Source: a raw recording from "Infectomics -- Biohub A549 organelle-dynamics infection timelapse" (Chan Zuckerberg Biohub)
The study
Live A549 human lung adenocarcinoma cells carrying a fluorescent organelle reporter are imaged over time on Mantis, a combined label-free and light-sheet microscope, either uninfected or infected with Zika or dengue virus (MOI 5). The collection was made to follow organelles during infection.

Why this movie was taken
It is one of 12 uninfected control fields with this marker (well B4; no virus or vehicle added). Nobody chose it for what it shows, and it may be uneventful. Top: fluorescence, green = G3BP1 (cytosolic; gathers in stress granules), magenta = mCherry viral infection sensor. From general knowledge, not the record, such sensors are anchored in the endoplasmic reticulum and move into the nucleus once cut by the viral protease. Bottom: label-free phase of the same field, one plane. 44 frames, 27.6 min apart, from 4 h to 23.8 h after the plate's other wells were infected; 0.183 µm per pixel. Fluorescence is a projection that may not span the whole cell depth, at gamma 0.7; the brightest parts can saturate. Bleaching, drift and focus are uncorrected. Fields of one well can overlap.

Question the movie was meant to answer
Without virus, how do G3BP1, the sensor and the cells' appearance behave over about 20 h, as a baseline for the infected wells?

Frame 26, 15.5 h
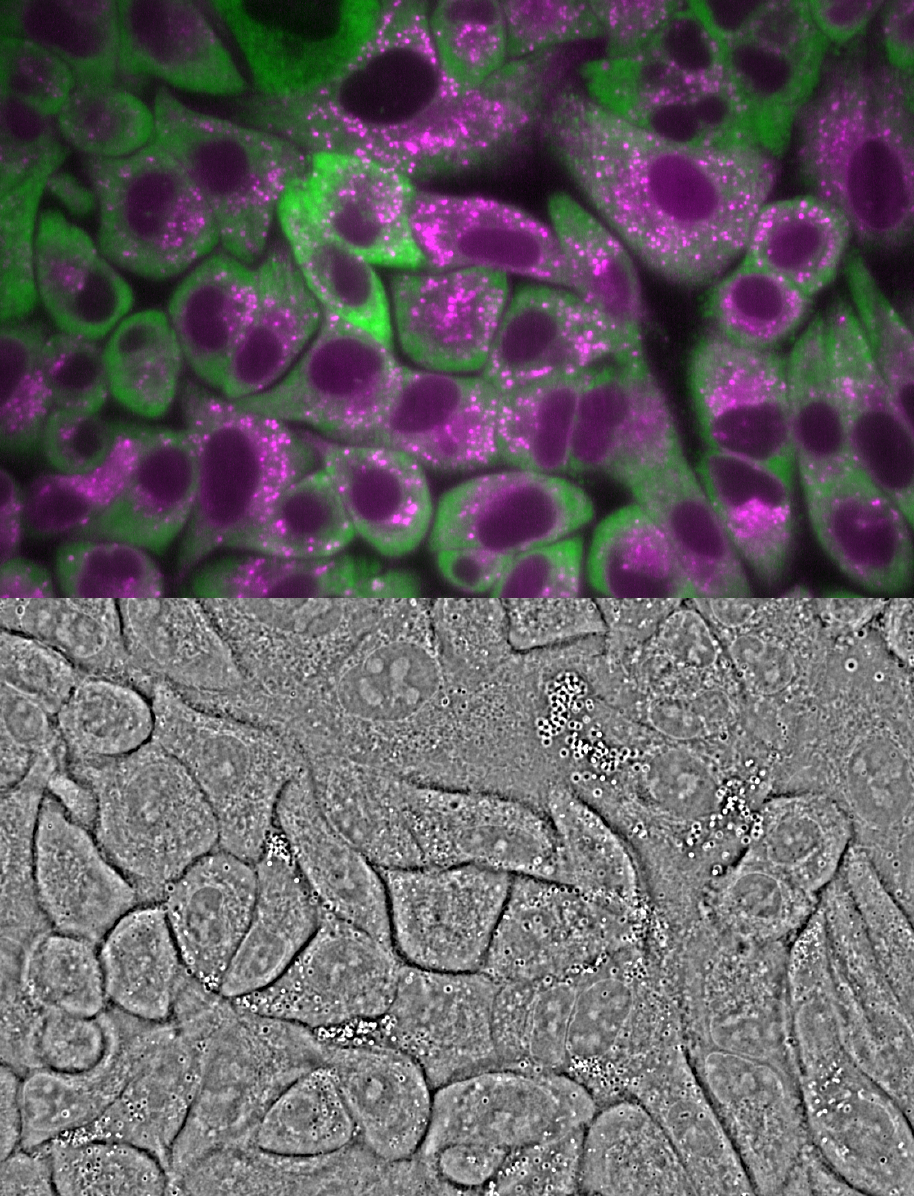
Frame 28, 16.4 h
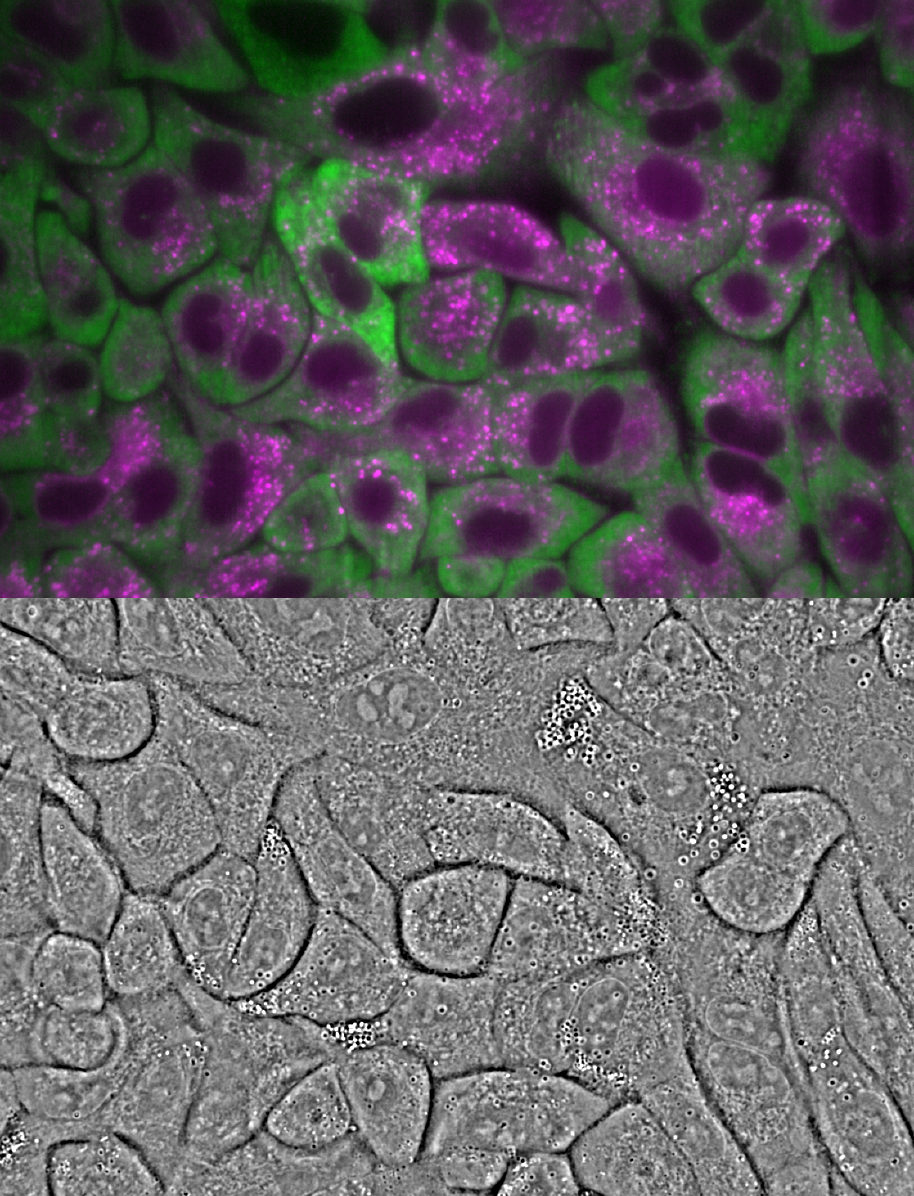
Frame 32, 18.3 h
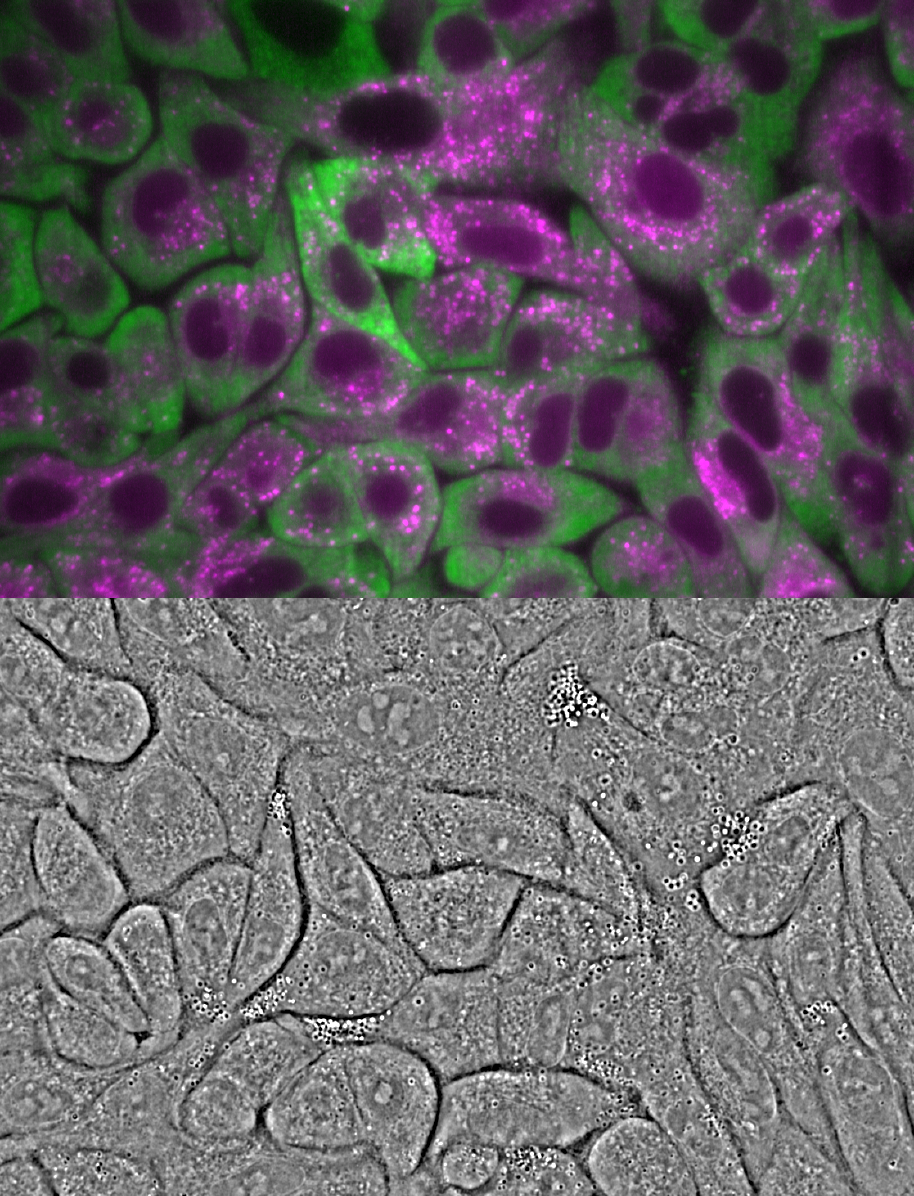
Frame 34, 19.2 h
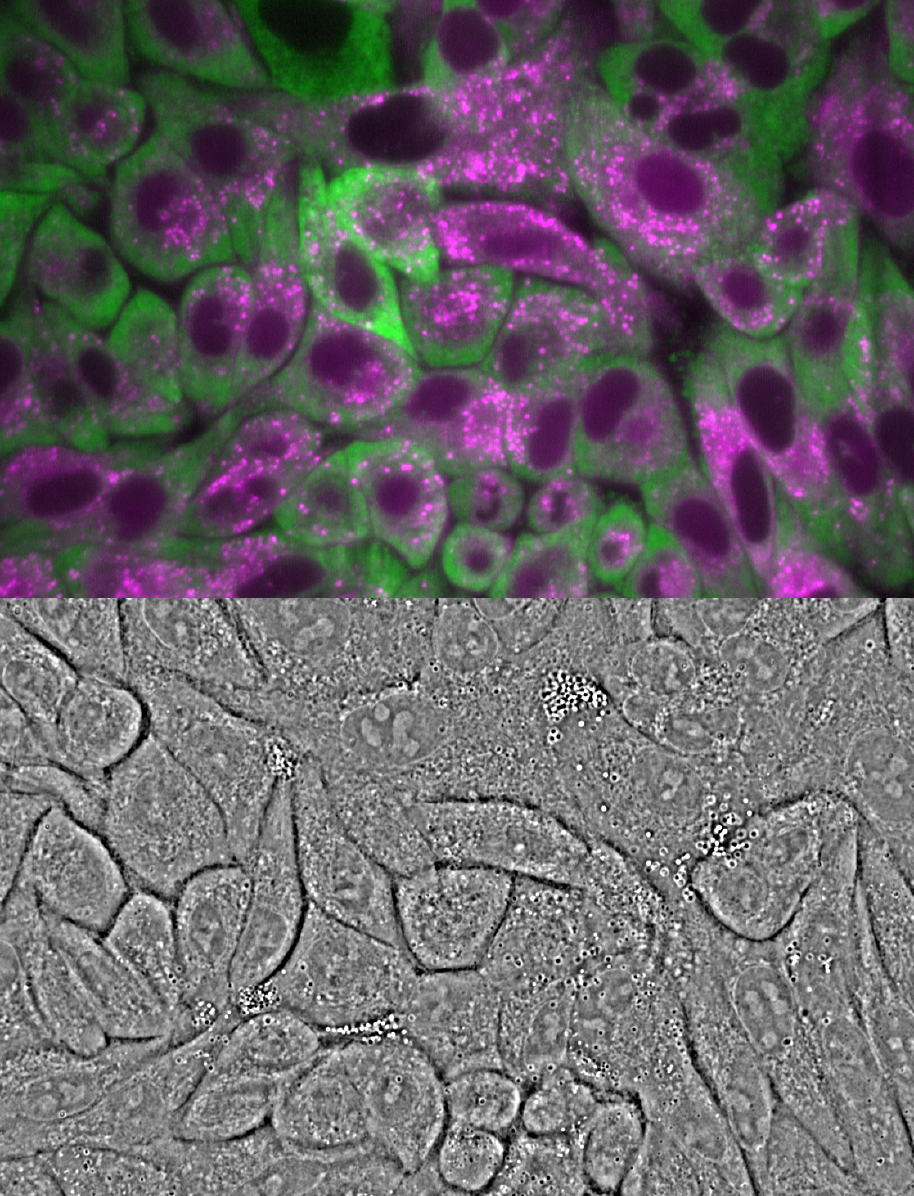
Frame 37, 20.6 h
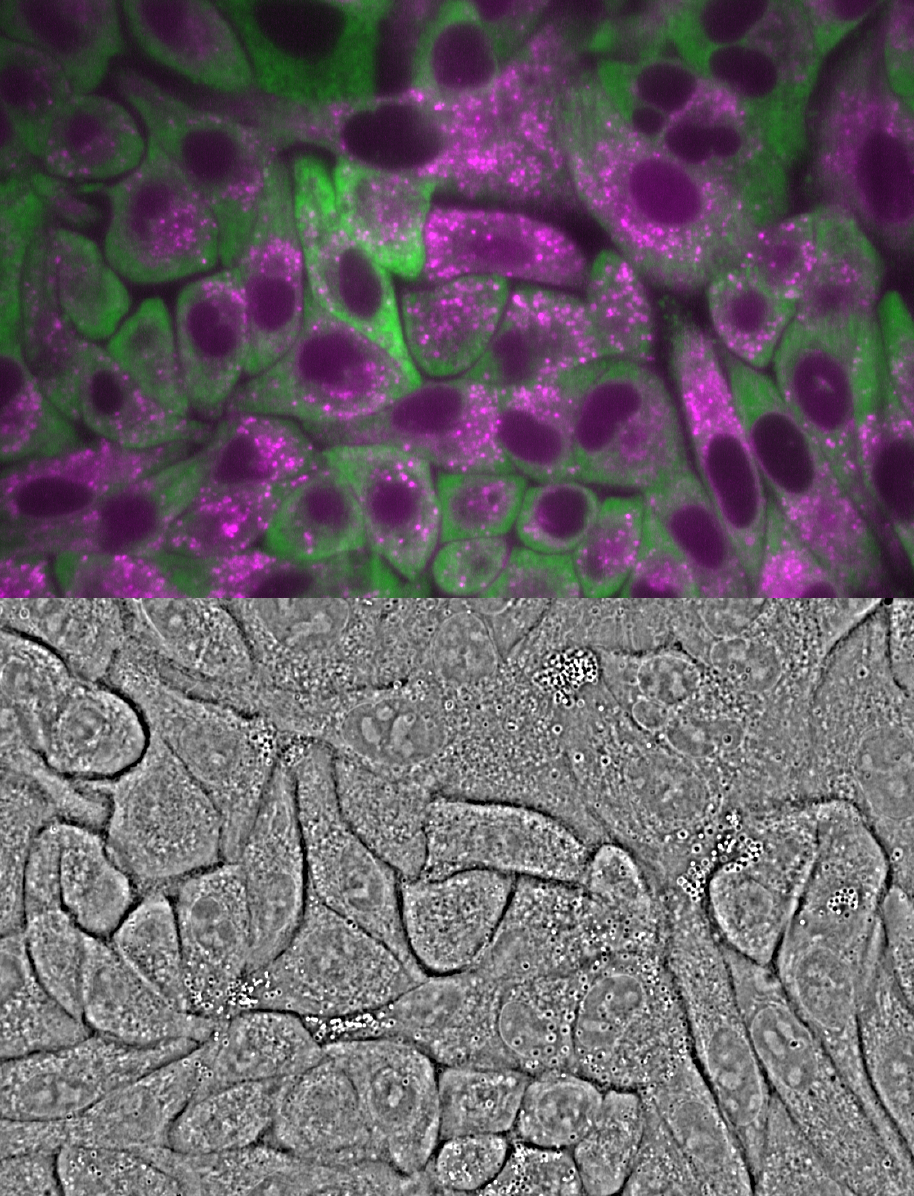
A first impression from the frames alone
One uninfected cell gradually loses its sensor-poor nuclear area and keeps that look for hours. Seen: this cell has a crisp sensor-poor nucleus until about 14.6-15.1 h. The nucleus then fades, and by about 21.5-23.8 h the cell is almost evenly filled with sensor signal and puncta, with no clear dark nucleus. The change is slow, occurs without division and lasts for hours, so the mitotic mixing in the notes does not explain it. It is the closest thing here to a sustained interphase 'infected' look. Inference: the cell most likely thickens, because phase shows a strong raised edge, and cytoplasm then projects over the nucleus. Protease-independent sensor release or a leaky nuclear envelope would be more interesting. A requirement for sustained interphase signal would not by itself exclude this cell.

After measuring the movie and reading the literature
Nucleus leaves the imaged layer, not infection-like
In one uninfected cell the dark nucleus slowly disappears from view, but a second, unrelated protein marker and the label-free image lose it too, so the nucleus has most likely moved out of the imaged layer, without the infection sensor having entered it.

The viral sensor should stay outside the nucleus until a viral protease frees it. One uninfected cell seemed to lose its sensor-poor nucleus and keep an even magenta look. Was this a false infection signal?

Two limits come first. The decisive test, the z-stack, is not available here. And sensor ratios in this punctate cell are noisy: with one of three cytoplasm references the sensor seems to rise over the nucleus before G3BP1 does.

The appearance is real: a crisp nucleus to about frame 26, none clear in frames 40-44, no division. But the second colour loses it too. G3BP1, a cytosolic protein unrelated to the sensor, rises over the nucleus from 0.11 to 0.62 of its cytoplasmic level, and ends at 0.64-0.65 with all three references, while the sensor ratio ends at 0.50-0.54, inside its own baseline range. Freed sensor does the reverse. In the dengue movie measured, 26 of 33 late nuclear measurements have more sensor inside than around (ratio above 1.2) while staying G3BP1-dark; in two B4 uninfected movies 0 of 552 do.

How the hole closes matters as well. A leaking nucleus should fill at constant size. This profile shrinks from 82-93 µm2 to about 50, rebounds to 77 at frame 32, then falls to almost nothing, and phase loses the envelope and nucleoli at about frames 34-36. That is expected of a rounded nucleus sliding out of a limited imaged layer. The projection itself, which may not span the cell's depth, can therefore produce the whole observation.

The cell is not unusual. Four others in this field lose their nuclear profile by eye; in the two measured, one stays without it and one regains it. Examples appear in 3 of 4 other uninfected movies: one in B4_000000, one running backwards in B4_001000, where a nucleus grows into view, and one in B1_000000, whose cells lack the sensor. B1_001001 gave no clear case.

I therefore support the first reader's preferred inference, refined: the nuclear section is lost, not merely covered. Why it moves (a taller cell, crowding, tilt) is untested. Sensor release is unlikely; a leaky envelope is unlikely but not excluded.

No paper accompanies the record. Background nuclear signal from out-of-focus light in such sensors is already described in PMC11203561, and correction by a second colour in PMC9640912. Practical point for this dataset: trust a nuclear sensor signal only where the nucleus is still G3BP1-dark. An evenly filled cell is not evidence of infection.

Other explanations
1. Protease-independent sensor release or accidental infection (about 2%). For: absolute sensor over the nucleus rises 38 to 70, starting before G3BP1 does. Against: G3BP1 later enters too, and cytoplasmic sensor rises 65 to 104. In dengue C4 late frames 26 of 33 nuclear measurements exceed a sensor nucleus/ring-median ratio of 1.2 with nuclei still G3BP1-dark (median 0.16); in two B4 movies 0 of 552 do. These are repeated measurements of nuclei, not cells. Using the ring's 25th percentile instead, some B4 nuclei pass 1.2 (95th centile up to 1.33), so the cut-off depends on the reference.

2. Leaky or ruptured nuclear envelope (about 3%). For: both proteins end up over the area. Against: a leak should fill a constant outline; here it shrinks and rebounds, and phase loses it. Not excluded without the z-stack.

3. Local focus or tilt change rather than a moving nucleus (a variant of the geometric class). For: a cluster of neighbours is affected. Against: one daughter regains its nucleus at frames 40-44 while the target has none.

4. A neighbour sliding over or under it (about 4%). Against: one clear outline and this cell's own G3BP1 level.

5. Mitosis: no daughters. Bleaching, saturation, display: signal does not fall, saturation small, contrast fixed.

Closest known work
Nearest: PMC11203561 (passages read), the ER-to-nucleus protease sensor PLpro-ERNuc. Same: says confocal imaging lowers background nuclear fluorescence in resting cells by suppressing out-of-focus light, and measures both colours in the same nuclear ROI. Differs: SARS-CoV-2 protease, no cell followed while its nucleus leaves the section.

PMC9640912 (passages read): FlavER, an ER-anchored NLS flavivirus reporter filmed in U2OS. Same: sensor type, mock and dengue live imaging, nuclear reporter divided by a second (ER) colour; no translocation seen in mock cells. Differs: the passages read do not discuss nuclei leaving the section.

PMC10092640 (passages read): in cultured MDCK layers height rises and cell area falls with maturity, and nuclei can be spread widely in z. Differs: not A549, no sensor.

PMC4726213 (opening of abstract only; not opened): uniform vertical shapes of cells and nuclei in monolayers.

Left as new: only a worked example in this dataset, no new biology.

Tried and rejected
Sensor ratio from the 25th percentile of cytoplasm was too noisy; replaced by a puncta-suppressed measure, still noisy and reference-dependent. Puncta index and phase texture over the nucleus did not discriminate. First automated nuclear run returned no output; replaced. Boxed measurements of the B1_000000 and B4_000000 cells failed because the boxes took in dark gaps, so those cases rest on eye. Drift, whole-field defocus, saturation and repeated frames tested and rejected. Cell height and area not measured; the frequency of vanished nuclei not estimated, because the segmentation cannot find them.

